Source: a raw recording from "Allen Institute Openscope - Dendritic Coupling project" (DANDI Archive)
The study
Awake, head-fixed mice, free to run on a wheel, watch habitual visual sequences that are violated in later sessions. Two depths of a visual cortical area are filmed at once to ask whether coupling between apical dendrites and cell bodies depends on how well visual input matches predictions.

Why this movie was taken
It is one recording of many, from a session without reversed movies. Male mouse 660986 (Rbp4-Cre;Camk2a-tTA;Ai93, 80 days old), lateromedial visual area; two-photon imaging of GCaMP6f in layer 5 pyramidal neurons (brighter when calcium rises with activity). Left: nominal depth 23 µm, aimed at apical dendrites. Right: 377 µm, aimed at cell bodies. A bright cell can ghost at the same spot in the other panel (crosstalk). Forward movies: 'flower' 0.8-9.8 s, 'worms' 10.8-19.8 and 20.8-29.8 s, 'Touch of Evil' 30.8-39.8 s and from 40.8 s to the end; 1 s blank screens between. Recorded running speed is 0 throughout. The 42.55 s excerpt has 160 frames, about 0.27 s apart, each averaging three raw frames (11.2 Hz), so brief events are blurred. Motion-corrected and denoised by the authors; fixed contrast set separately per panel, gamma 0.7. Scale not recorded; orientation may be rotated or mirrored.

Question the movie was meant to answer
Does calcium signal change in either plane during the familiar movies and blanks, where and when, and are changes in the two planes related?

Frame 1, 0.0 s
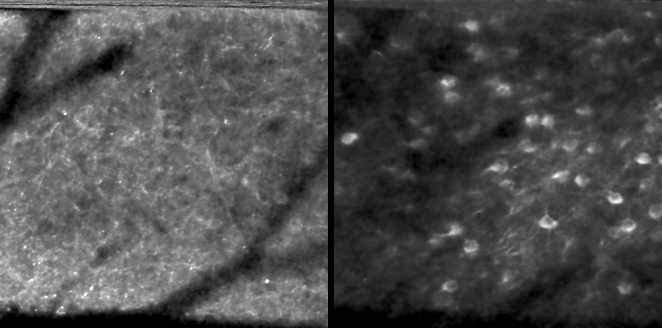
Layer 5 pyramidal neurons are built to compare two input streams. Their somata and basal dendrites collect largely local and feedforward drive, while the apical trunk climbs to layer 1, where the tuft receives much of its feedback from other areas. In other work, back-propagating spikes and dendritic calcium spikes link the two compartments, and this recording probes that coupling while a still mouse watches familiar movies that should match its predictions.

In the superficial plane, thin processes and bright puncta form a dense felt, consistent with tuft branches, some perhaps cut in cross-section. Blood vessels, which lack GCaMP6f, cross it as dark bands. In the deep plane, scattered somata stand out from dimmer neuropil. Several have a bright cytoplasmic rim around a darker nucleus, the nuclear exclusion expected of healthy GCaMP-expressing cells, and one shows a tapering process leaving its soma.

The first movie has not started, so this is a pre-movie reference. Somata already differ in brightness, but a single frame cannot separate ongoing calcium activity from differences in expression or focus. Nor can it show which tuft branch belongs to which soma, so any later match in timing between planes will not by itself prove they are the same cell.

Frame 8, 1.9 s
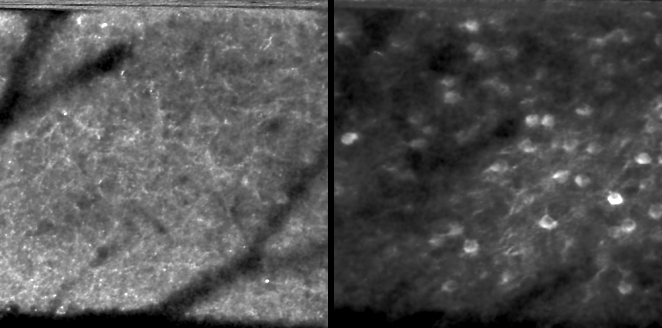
Several layer 5 somata are recovering from activity that preceded the recording. At least four, including the pair of bright cells in the upper half of the deep plane, lose much of their signal within about 0.5-1 s, while neighbours such as the adjacent twin somata hold steady. Most of this fall comes before the flower movie starts at 0.8 s, so it is probably calcium being pumped out and GCaMP6f releasing it after earlier spikes, rather than visual suppression. Some of the starting brightness differences were therefore activity.

About a second into the movie, one already bright soma on the far side of the field brightens sharply between 1.6 and 1.9 s, its dimmer centre filling in, consistent with a burst of spikes. Over the same moments, a few tuft puncta near the upper vessels brighten. No bright soma lies at the matching spot below, which argues against crosstalk. Soma and puncta lie far apart laterally, so their shared timing could be common drive or chance, and one onset does not establish a visual response.

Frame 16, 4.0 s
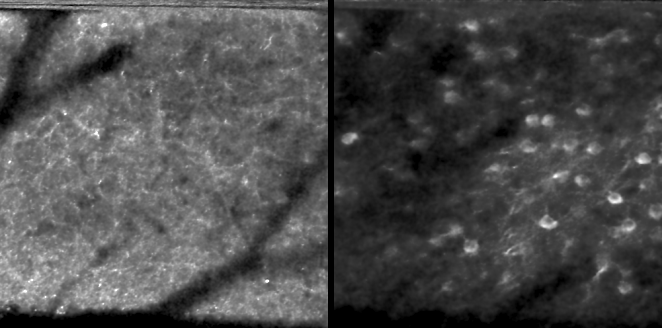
Activity during the flower movie stays sparse and staggered. The soma that brightened near 1.9 s is recovering, its dimmer nucleus visible again by about 2.7 s, as expected if a brief burst ended and calcium was cleared.

Other layer 5 neurites then take turns. A cluster of short processes in the lower deep plane flares near 2.1 s, dims, and flares again at 3.2-3.7 s, while a process beside the lower vessel rises after about 2.9 s, peaks near 3.7 s and begins to fall. These are probably dendrites carrying calcium from spikes, though their parent somata cannot be traced. One blurred soma brightens briefly around 2.9-3.2 s.

In the superficial plane, a thin branch lights along its length at 2.9 s and fades within about a second. A separate group of puncta on the opposite side brightens at 4.0 s. Neither has a bright match below, so crosstalk is unlikely. The branch may be a tuft dendrite with a local or back-propagating event, or possibly an axon. Timing in the two planes overlaps, but no consistent pairing appears.

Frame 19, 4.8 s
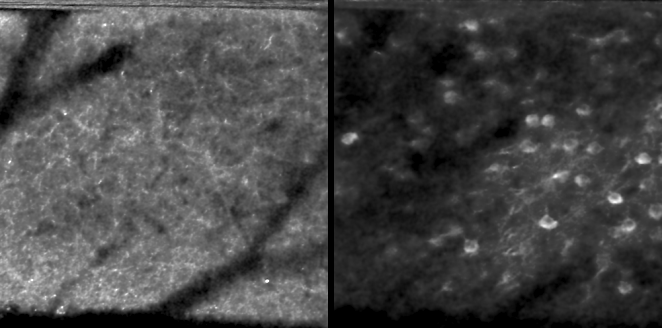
Both compartments are now mostly clearing calcium, with no strong new event in either plane. In the superficial plane, the group of puncta that lit at 4.0 s is still bright at 4.3 s but back near the surrounding felt by 4.5 s. Because its neighbouring spots fade together, they may belong to one tuft branch or a small axonal arbor that was active briefly. In the deep plane, the process beside the lower vessel drops most steeply between 4.0 and 4.3 s, then sinks further. The neurite cluster nearby also dims, as does at least one soma in the middle group, while the brightest rimmed somata hold steady.

Falls of a few hundred milliseconds fit calcium extrusion and GCaMP6f unbinding after spiking stops. The flower movie is still playing, so these declines are not responses to its ending. Their overlap across planes is weak evidence for coupling, since the indicator gives unrelated events similar decays.

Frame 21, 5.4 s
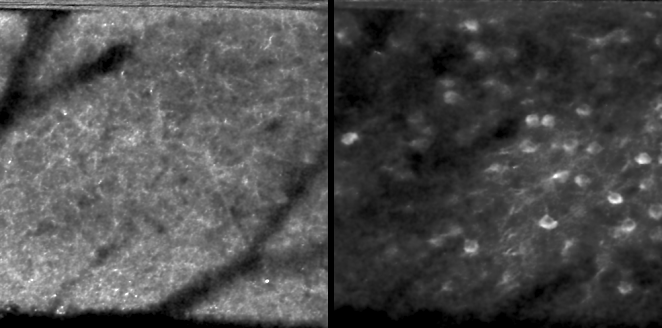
Layer 5 activity is near a quiet baseline midway through the flower movie, with no strong new event in either plane. In the deep plane, the process beside the lower vessel keeps its reduced signal, as expected if its calcium has largely been cleared and no further burst has followed. The twin somata and the brightest rimmed cells hold steady with their nuclei still dim, so their brightness probably reflects resting calcium and expression more than ongoing spiking. A small, faint spot near the bright soma at the far side of the field may be rising by 5.4 s, but this is too slight to call activity yet.

The tuft felt in the superficial plane keeps its pattern of branches and puncta, slightly softened, probably by a small focus change rather than calcium. Continuous visual input is therefore not driving a visible population-wide response here, though sparse or weak spiking could go undetected. With both compartments quiet, this interval says little about their coupling.

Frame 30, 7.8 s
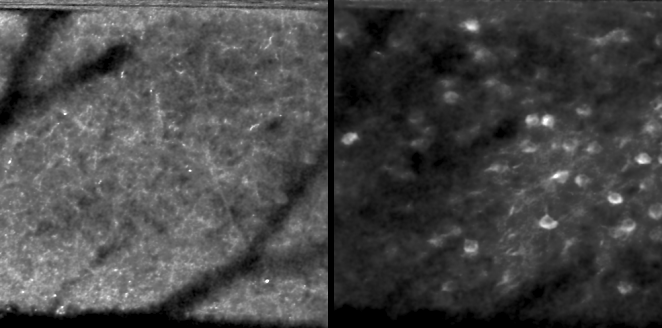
Layer 5 has left its quiet spell and is active again, with neurons firing in turn rather than together. A soma near the upper edge brightens abruptly by 6.2 s, peaks around 6.4 s and is still above its earlier level at 7.8 s, probably after a strong burst. A wedge-shaped soma in the middle group rises and peaks with it, while the rimmed soma with the tapering process barely changes. By 7.0 s one twin soma and a cell in the group below have risen. The latter recovers by 7.5 s, whereas the twin peaks near 7.2 s and is still elevated at 7.8 s. Its partner changes little, so neighbours are not simply sharing one signal.

In the superficial plane, faint blobs appear directly above the upper soma at 6.2-6.4 s and above the twin at 7.0-7.2 s, so both are best read as crosstalk, not tuft activity. By contrast, puncta near one border at 7.0-7.5 s, another punctum from about 7.5 s and a short branch at 7.8 s brighten without bright matches below and are probably genuine neurite signals. The border puncta overlap the twin's burst but lie far from it laterally. The short branch peaks about half a second or more after the somatic peaks, which argues against simple back-propagation from those bursts.

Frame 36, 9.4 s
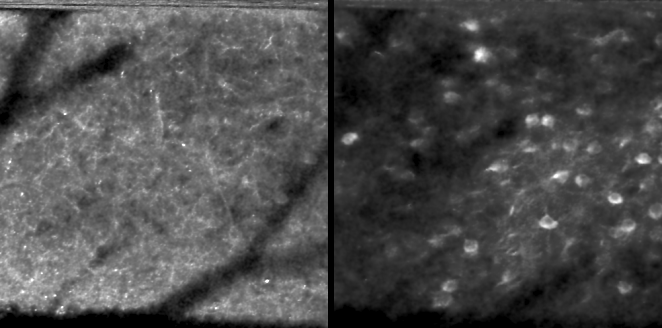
Layer 5 keeps firing in sequence late in the flower movie, now with its strongest somatic event so far. A previously dim soma just below the upper-edge cell brightens abruptly between 8.3 and 8.6 s, peaks near 8.8 s and is falling by 9.4 s, probably after a spike burst. Its signal fills the cell outline while the twins barely change. A short neurite in the middle group flares separately at 8.3-8.6 s, then fades. By 9.4 s a flattened soma nearby and a cell near the lower edge are rising.

In the superficial plane, a blob appears directly above the bursting soma at 8.6-8.8 s and fades with it, as crosstalk would. The short branch active at 7.8 s has faded, and a longer, vertical branch brightens along its length at 8.8-9.1 s, most strongly at one end, then dims. It lies away from the blob and has no bright match below, so it is probably a real dendritic or axonal signal. It closely follows the large somatic event, but its peak lags by about a frame, and a single overlap cannot show that they belong to one cell.

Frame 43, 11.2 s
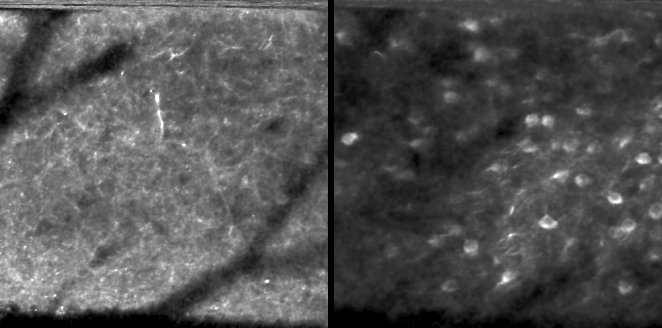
Layer 5 quiets across the flower movie's end and the blank, then becomes active in both planes soon after the worms movie starts. The strongly active soma just below the upper-edge cell keeps clearing calcium. The flattened soma peaks near 9.6 s and falls, and the lower-edge cell dims from 9.9 s. These staggered declines began around the 9.8 s offset, so they fit ending bursts better than a shared offset response.

Between 11.0 and 11.2 s, a small pyramidal-looking profile beside the lower vessel becomes bright, joined by short neurites near the cluster and in the middle group. The process that flared beside the vessel near 3.5 s stays at rest, so this is a different set of cells. In the superficial plane, the vertical branch relights more strongly than before, along with a short branch near the upper vessel. The vertical branch has no bright match below, arguing against crosstalk.

This clustering, about 0.2-0.4 s after movie onset, is the best hint so far of shared visual drive, though one onset could be coincidence. The soma that preceded the branch's earlier event stays dim, which weakens that pairing.

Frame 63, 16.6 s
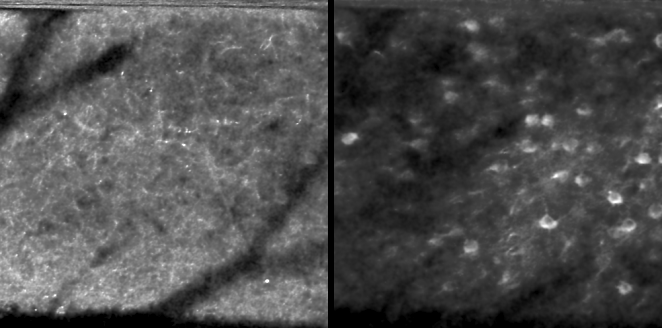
The activity that followed worms onset was short-lived. Most of it clears by about 13 s while the movie continues, and layer 5 returns to scattered events. A small cell neighbouring the profile by the lower vessel is bright at 12.0-12.3 s, and both have dimmed by 13.1 s, as has the vertical branch above. A spot in the middle soma group then lights at 14.7 s, while a small spot abutting a bright rimmed soma is raised at 14.7-15.8 s. This spot may be a proximal dendrite or a crossing neurite. A blurred cell at the far side brightens by 15.8 s and recedes by 16.6 s.

In the superficial plane, an oblique branch pair lights at 13.9-14.2 s. Rows of puncta then light together at 16.1-16.3 s and are fading by 16.6 s, perhaps varicosities of one or a few axons, or beaded tuft branches. The twin somata beneath part of them barely change, arguing against crosstalk. A cell cut by the deep plane's far border brightens at 16.1 s together with the rows. It lies well away from them, so this shows shared timing but not a paired cell.

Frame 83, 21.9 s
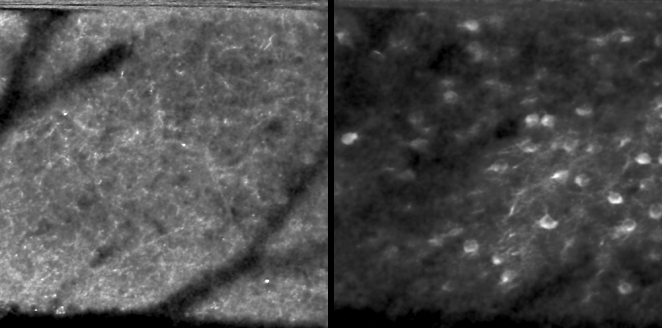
Layer 5 quiets through the end of the first worms showing and becomes active again at the start of the second. The rows of puncta clear by 17.4 s, when a soma near the upper far side and a patch of tuft neurites near the lower edge brighten. A flattened soma just below the twins follows with a brief burst at 17.7-17.9 s, and all have largely recovered by 18.5 s. Small groups of superficial puncta light at 18.7-19.3 s, before movie offset, with little below except a cell at the far border, and both planes are nearly silent in the blank.

Between 20.9 and 21.1 s, about 0.3 s into the movie, the pyramidal-looking profile near the lower vessel, a spot by the neurite cluster and a separate short neurite become bright together. These are the same structures that were active 0.2-0.4 s after the first worms onset, and they were at rest late in the blank. By 21.9 s the profile is dimming, its small neighbour is past its peak, and fine neurites near the middle group stand out, probably dendrites filling with calcium.

The same set answering twice at the same delay makes visual drive by the worms opening likely. The tuft plane shows only faint oblique branch signal, and the vertical branch seen at the first onset does not return, so coupling remains undemonstrated.

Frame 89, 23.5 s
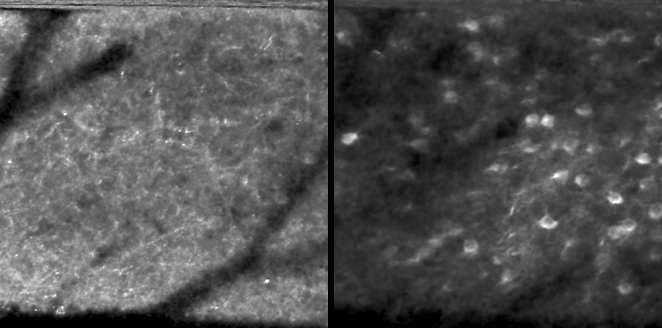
Layer 5 continues to fire in turn during the second worms showing. One twin soma brightens abruptly at 22.5 s, its signal filling the cell, stays high at 22.7 s and has lost more than half of that rise by 23.0 s, with a weak tail after that, consistent with a brief spike burst. Its partner barely follows, so the burst belongs to one cell. Meanwhile, the small cell near the lower vessel drops steeply by 22.2 s and then fades slowly as it clears calcium.

At 23.5 s both planes become active. Below, an oblique, elongated profile lights with a process extending from one end, probably a dendrite or a tilted cell and its dendrite, and a cell abutting a rimmed soma also rises. Above, puncta light together at the same sites as in the rows seen near 16.3 s, though more weakly. The twin was well past its peak, which argues against crosstalk or direct back-propagation from its burst. The rows' recurrence at a different point in the worms movie weakens the case that a particular image drives them.

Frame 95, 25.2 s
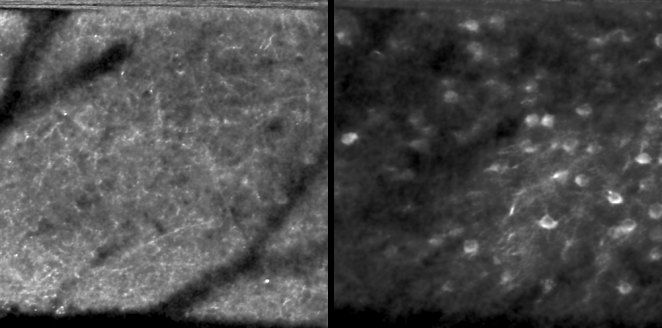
Layer 5 now produces its strongest tuft event so far, closely timed with a dendrite-like signal below. In the superficial plane, a long branch with a side twig and several branches near the lower edge start rising at 23.8 s, peak around 24.1-24.4 s and have lost most of their signal by 25.2 s. Such synchrony over separated branches probably reflects one neuron's tuft, filled by a dendritic calcium spike or back-propagating burst, though several coactive cells are possible.

In the deep plane, a curved process in the middle group rises in the same frame, peaks with the branches and fades in parallel. An isolated short superficial segment lies above its brightest end, so it is probably crosstalk; the larger branches have no comparable deep match. This is a good candidate for linked compartments, but the neurite at the curve's brightest end also flared at 8.3 and 11.5 s without these branches, so the two are not always active together. It may be a separate fibre crossing there, or low-rate spikes may fail to reach the tuft.

The oblique branch pair relights at 24.1-24.4 s, about 3.4 s into the worms movie, as it did in the first showing, a second sign of stimulus-locked activity. The rows of puncta and the elongated deep profile have faded by about 24.4 s. By 25.2 s a cell near the lower edge is rising, with the movie still running.

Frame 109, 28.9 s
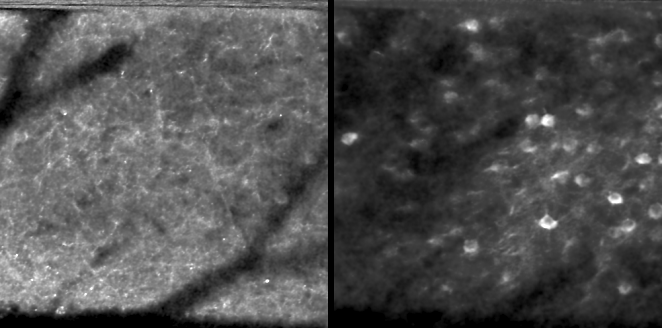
Layer 5 first clears calcium from the preceding activity, then builds a new group of somatic signals late in the second worms showing. Below, the curved process fades gradually and the spot abutting the rimmed soma is nearly gone by 27.0 s, while one lower-edge cell peaks near 25.7 s before receding. The soma with the tapering process then brightens, mainly from 28.1 to 28.9 s, with its nucleus still dim, probably through modest spiking. By 28.9 s one twin has brightened abruptly, as in a burst, and the upper-edge soma has also risen.

In the superficial plane, the row of puncta flares at 26.2-26.5 s and has mostly faded by 27.0 s while the twins below hold steady, arguing against crosstalk. Both this flare and that at 16.1-16.3 s begin about 5.3 s into the worms movie; the weaker activation at 23.5 s has no such partner.

The rows are not alone. The spot abutting the rimmed soma and the blurred far-side cell both peak about 5 s into each showing, and a cell at the far border about 6 s in, as the onset group and the oblique branch pair also kept their times. Recurrence of this many distinct neurites and cells at matching moments is best explained by stimulus-locked input. The later somatic rises have no partner in the first showing and no clear tuft counterpart.

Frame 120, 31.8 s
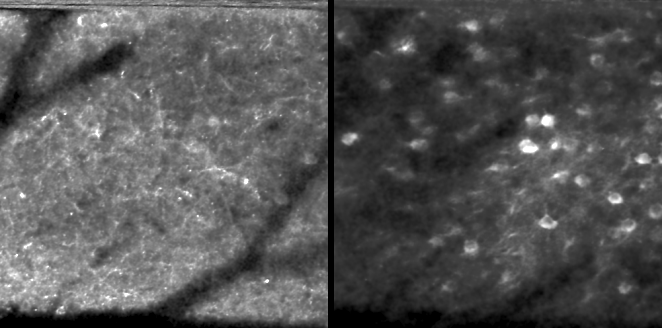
Layer 5 now fires the strongest bursts in both compartments so far. The twin already rising at 28.9 s is far brighter by 29.2 s. Calcium signal fills its soma and short processes, probably dendrites, while its partner barely follows. Several thick superficial branches near the lower edge begin in the same frame, 28.9 s, and are intensely bright along their lengths at 29.2-29.7 s. A faint deep mark beneath one of them is probably crosstalk downward, so they are probably genuine tuft dendrites. The spot directly above the twin, which fades with it, is best read as crosstalk.

The branches have mostly cleared by about 30.5 s while the twin is still elevated at 31.8 s, as expected if thin dendrites extrude calcium faster than a large soma. This is the closest pairing of strong events yet, but the branches stayed dark during the twin's weaker bursts near 7.2 and 22.5 s, and they lie far from it laterally, so shared identity is unproven.

Two somata peak at 30.0 s but are already rising by 29.7 s, too close to the 29.8 s offset to call an offset response. A soma in the upper far part of the field bursts at 31.3 s, 0.5 s into 'Touch of Evil'. By 31.8 s the flattened soma below the twins, a star-shaped upper profile, and an oblique superficial branch with scattered puncta are bright together, perhaps through shared visual drive.

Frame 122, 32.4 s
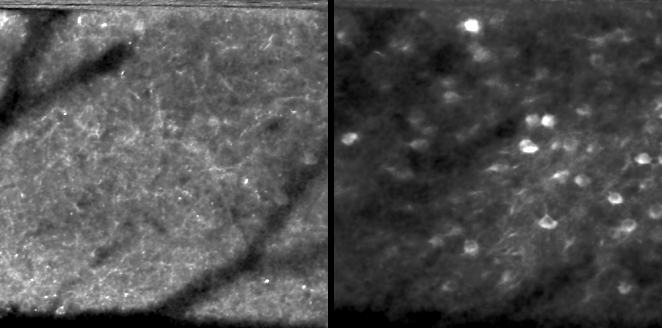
Layer 5 activity passes from one set of neurons to another about 1.5 s into 'Touch of Evil'. The flattened soma below the twins gains further calcium and fills its outline by 32.1 s, then drops by 32.4 s, so its burst has probably ended. The star-shaped profile was already past its peak and fades steadily, as does the small cell beside the flattened soma. By 32.4 s the upper-edge soma has jumped from modest to very bright within one frame, probably on a strong spike burst. The burst twin keeps clearing slowly.

In the superficial plane, the oblique branch brightens to a peak at 32.1 s together with puncta scattered over much of the plane, including those beside the upper vessels that lit near 1.9 s and the group active at 4.0 s. Most have cleared or more than halved by 32.4 s. They rise and fall in the same frames as the flattened soma, but their wide scatter suggests many fibres, perhaps axons, recruited together rather than one cell's tuft. Shared input therefore explains the match at least as well as linked compartments.

Faint blobs directly above the flattened soma at 31.8-32.1 s and above the upper-edge soma from 32.4 s repeat the match seen at 6.2 s and are best read as crosstalk. They leave the upper-edge burst without a convincing tuft counterpart.

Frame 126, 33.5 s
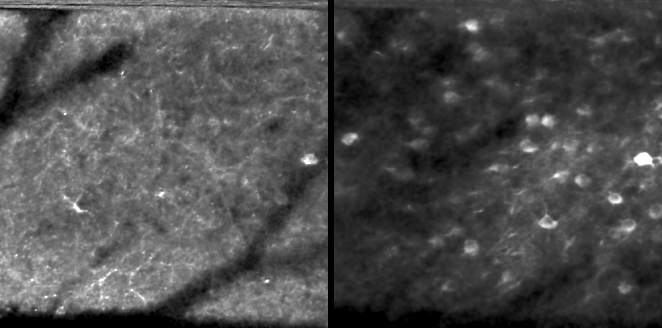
Layer 5 now produces strong calcium signals in both compartments together, about 2.3-2.7 s into 'Touch of Evil'. Below, a rimmed soma near the far border, with short processes attached, is at rest at 32.9 s, brightens abruptly by 33.2 s and is intensely bright by 33.5 s, its dim nucleus lost in the signal, as after a strong spike burst. Meanwhile the upper-edge and flattened somata recover from their bursts.

In the superficial plane, branches near the lower edge, a compact forked segment and a punctum all appear in the same frame as the soma, 33.2 s, and brighten with it to 33.5 s. None has a bright deep match, so these are probably real neurite signals, likely tuft dendrites. The blob directly above the bursting soma grows with it and is best read as crosstalk.

The parallel rise fits coupling or shared input, but no order can be read within one frame and the branches lie far from the soma. They run along different paths from the lower-edge branches of 24.1 and 29.4 s, so this looks like another cell's tuft and does not bear on the earlier pairings.

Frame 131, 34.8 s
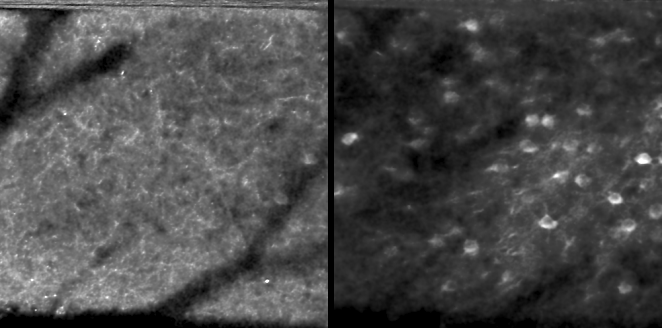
Both compartments clear the calcium from the joint event at 33.5 s, and then a different set of superficial branches takes over. The compact forked segment and its punctum fade by 34.0 s along with the lower-edge branches. The bursting soma below declines more slowly and its rim-and-nucleus pattern starts to return by 34.8 s, as expected if its burst has ended and a larger volume takes longer to clear.

On the far side of the superficial plane, a branch rises faintly around 33.7-34.0 s, is brightest at 34.3-34.5 s and largely recovers by 34.8 s. A short process beside the crosstalk blob lights at 34.3-34.5 s while the soma below is falling, so it is probably real tuft signal rather than crosstalk. Their synchrony suggests one tuft, but both peak about 0.8 s after the soma, arguing against simple back-propagation from that burst. A cell toward the lower far side brightens modestly around 34.0-34.3 s, too little to establish a pairing.

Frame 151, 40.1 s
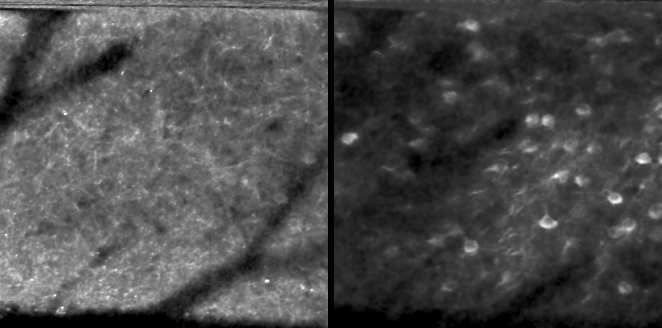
Layer 5 returns to sparse firing for the rest of this 'Touch of Evil' showing, with one clear somatic burst. The far-side rimmed soma that fired near 1.9 s starts rising by 35.9 s and is intensely bright at 36.1-36.4 s. Its short processes also stand out, probably as spike-driven calcium fills its proximal dendrites. By 37.5 s its signal has gone and the dark nucleus is clear again, while the soma that burst at 33.5 s continues its slow recovery. The soma with the tapering process rises modestly around 37.2-37.5 s, shortly after a small cell near the lower vessel has risen at 36.9-37.2 s.

In the superficial plane, the spot directly above the new burst at 36.1-36.4 s is best read as crosstalk. A row of puncta beside the upper vessel lights at 37.5-37.7 s and is gone by 38.3 s. With no bright match below, these are probably axonal varicosities or beaded tuft branches, but they light far from the burst and over a second after its peak, so pairing is weak.

Both planes are quiet by 38.5-39.3 s, and at 40.1 s, 0.3 s into the blank, neither shows an obvious offset response.

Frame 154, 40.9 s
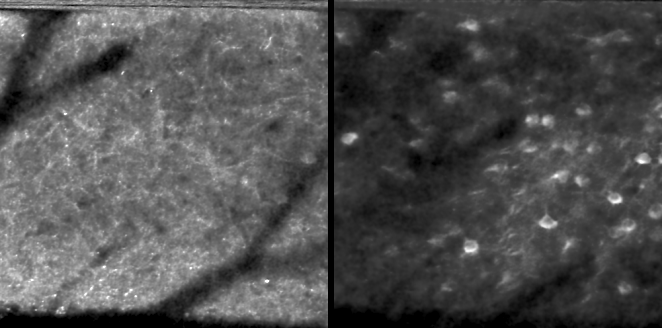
Layer 5 begins to reactivate across the end of the blank and the restart of "Touch of Evil". In the deep plane, a rimmed soma lying apart from the middle group, toward the lower edge, may start rising by 40.7 s and is clearly brighter at 40.9 s. Its dim centre is still visible, consistent with a modest spike-driven calcium rise. A short neurite farther across the field also stands out more, while the twins and most other somata hold steady.

In the superficial plane, puncta near the lower edge begin to brighten by 40.4 s and remain raised through 40.9 s. They have no comparably bright deep match, so they are probably calcium signals in axonal varicosities or small tuft branches.

The puncta rise before the movie restarts at 40.8 s, so they cannot be a response to it. The soma's clear rise comes only about 0.1 s after onset, which leaves little time for a visual response. The puncta lead the soma, which argues against simple back-propagation from it, but nothing here shows that the two are connected.

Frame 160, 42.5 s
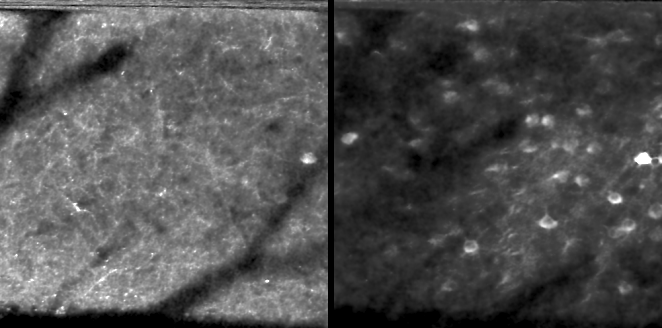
The far-border layer 5 soma that burst at 33.5 s bursts again, and part of the same set of superficial neurites lights with it. It begins rising around 41.5-41.7 s, steps up sharply by 42.3 s and is intensely bright to 42.5 s, its nucleus lost in the signal. An adjoining profile also brightens. Above, the forked segment, the punctum and one of the lower-edge branches step up at 42.3 s on the same courses as before, without bright deep matches; the other lower-edge branches stay dark. Separate puncta at the side of the plane peak earlier, near 41.7-42.0 s. The growing blob directly above the soma is again crosstalk.

This recurrence strengthens the pairing seen at 33.5 s, and is now the best evidence for linked compartments. The soma's weak early rise has no neurite counterpart and its sharp step does, as if only strong bursts reach the tuft. Common input remains possible and shared identity is unproven.

The burst comes about a second earlier in 'Touch of Evil' than before. The flattened soma, the star-shaped profile and the widespread puncta that fired 1.0-1.3 s into the first showing are silent now. This opening is therefore not driving the same cells at the same times, unlike the two worms showings.

Meanwhile, the rimmed soma active at 40.9 s has fallen by more than half by 41.5 s, consistent with a brief burst.

